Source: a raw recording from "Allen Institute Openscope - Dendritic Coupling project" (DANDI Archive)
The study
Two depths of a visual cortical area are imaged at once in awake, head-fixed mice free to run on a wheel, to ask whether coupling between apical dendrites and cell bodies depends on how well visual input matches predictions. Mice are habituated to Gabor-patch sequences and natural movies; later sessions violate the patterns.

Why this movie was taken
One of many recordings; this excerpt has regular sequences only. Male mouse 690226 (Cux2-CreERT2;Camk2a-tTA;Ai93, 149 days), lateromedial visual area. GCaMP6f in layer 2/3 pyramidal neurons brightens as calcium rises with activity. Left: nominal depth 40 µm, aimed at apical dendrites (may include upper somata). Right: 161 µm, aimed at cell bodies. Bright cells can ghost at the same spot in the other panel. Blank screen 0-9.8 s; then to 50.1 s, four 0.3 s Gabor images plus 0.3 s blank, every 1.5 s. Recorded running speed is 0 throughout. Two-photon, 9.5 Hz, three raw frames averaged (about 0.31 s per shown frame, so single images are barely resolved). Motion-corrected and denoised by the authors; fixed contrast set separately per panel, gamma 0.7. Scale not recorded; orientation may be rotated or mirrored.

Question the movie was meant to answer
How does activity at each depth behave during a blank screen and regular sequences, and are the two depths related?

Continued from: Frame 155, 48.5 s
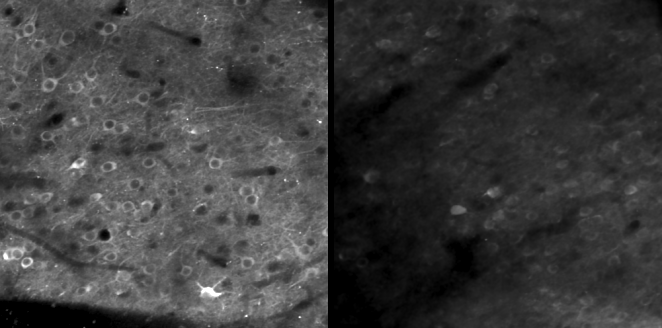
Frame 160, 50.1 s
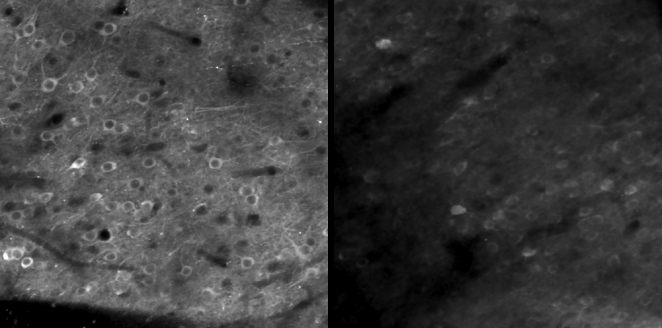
The layer 2 neuron near the tissue edge ends its burst and clears its calcium within about a second. Its soma and dendrites stay intensely bright at 48.8 s; by 49.2 s the thin dendrites are largely dark while the soma still glows, and by 49.8 s the soma is nearly at rest. Faster clearance in thin processes probably explains this order, as in the branching dendrite, which stays quiet.

At depth, the soma with the tapering process fades by 49.2 s. A soma near the field corner climbs from 48.5 to 49.2 s, dips at 49.5 s and rises again to 50.1 s, suggesting repeated spiking; another below the lower vessel follows the same pattern, and a third peaks at 49.8 s. A thin deep process lights up only at 50.1 s.

The corner soma rises as the edge neuron fades, at a distant position, giving no sign of coupling between those two. Across this excerpt, blank screen and regular sequences both bring sparse activity that shifts between cells, with one broad episode near 31.5 s. No consistent image-locking appears, and no reliable pairing of individual structures between depths.

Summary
Layer 2/3 pyramidal neurons fire sparsely, and GCaMP6f reports their spikes and dendritic events as calcium rises that outlast them. Deep somata took turns from the blank screen (0-9.8 s) through the regular sequences. The main exception was 31.2-31.5 s, when many cells and the neuropil brightened briefly at both depths. The nucleus-filled deep neuron brightened within a second, and its dendrites filled in episodes near 1.3, 7.6, 10.4, 14.2, 17.6, 18.9 and 23.3-24.9 s. Its soma then dimmed and by 50.1 s was well below its starting level, so it could still clear calcium.

In the shallow plane, which mixes upper layer 2 somata with processes, a branching, probably spiny dendrite filled as a unit near 13.6, 18.0, 20.2, 22.4-23.3, 25.8 and 29.0 s, again moderately at 30.9 s and weakly at 43.5 s. Each event probably reflects a spike burst, a dendritic spike or both. Other shallow neurons fired briefly (12.0, 30.6, 48.5 s), an edge cluster of processes flared repeatedly, and probable axons flared as beaded lines. A deep spiny dendrite filled at 33.4, 35.6 and, most widely, 39.1 s. Thin processes generally cleared calcium before somata or thicker segments.

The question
The movie answers partly. It clearly shows sparse, shifting activity at both depths during the blank and the sequences. No structure followed each sequence: calcium onsets were spread evenly over the 1.5 s cycle at both depths, and the branching dendrite's onsets came early in some sequences (13.2, 17.3, 22.4 s) but later in others (19.5, 29.0 s). Responses to only some sequences, or weaker ones, could be missed.

The depths are related loosely. Overall activity rose and fell together, most clearly at 31.2-31.5 s, in different lateral regions of the two planes, so crosstalk alone cannot explain it. Outside that episode the link is weaker and depends on the region compared. Shared input or brain state is the likely cause. Individual pairs matched only sometimes: the deep nucleus-filled neuron started with the branching dendrite at 17.3 and 23.3 s, but fired without it at 7.6 and 10.1 s, and deep cells fired without an evident shallow counterpart at 32.8 and 39.1 s. No process could be traced between planes, so coupling within single neurons stays open.

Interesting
First, the branching dendrite's large events cluster between 13 and 31 s, every 2-4 s, with only one weak refilling afterwards. Its neuron may have entered a temporary burst-prone state, coinciding with stimulation by chance. The clustering is clear; its cause is a guess. Longer recordings with pupil tracking, and shuffled event times, could test it.

Second, the nucleus-filled neuron was bright until about 25 s, then dimmed over the next ten, with a half-time near 1.8 s. Repeated bursts summing on slow clearance, perhaps from heavy indicator expression buffering calcium, would explain both phases; the decline is certain, the cause is not. Targeted electrical recording, and later histology for cell health, would help.

Third, the 31.2-31.5 s episode could be an arousal fluctuation or a chance grouping. Mice with this indicator transgene can show epileptiform events, rarely with this Cre driver (1 of 7 mice) and usually recurring faster than 0.1 per second [PMC5604087]. A single episode, within about half a second, in patches rather than across the field, does not look like that, but 50 s is short. Field-potential recording and pupil tracking would separate these.

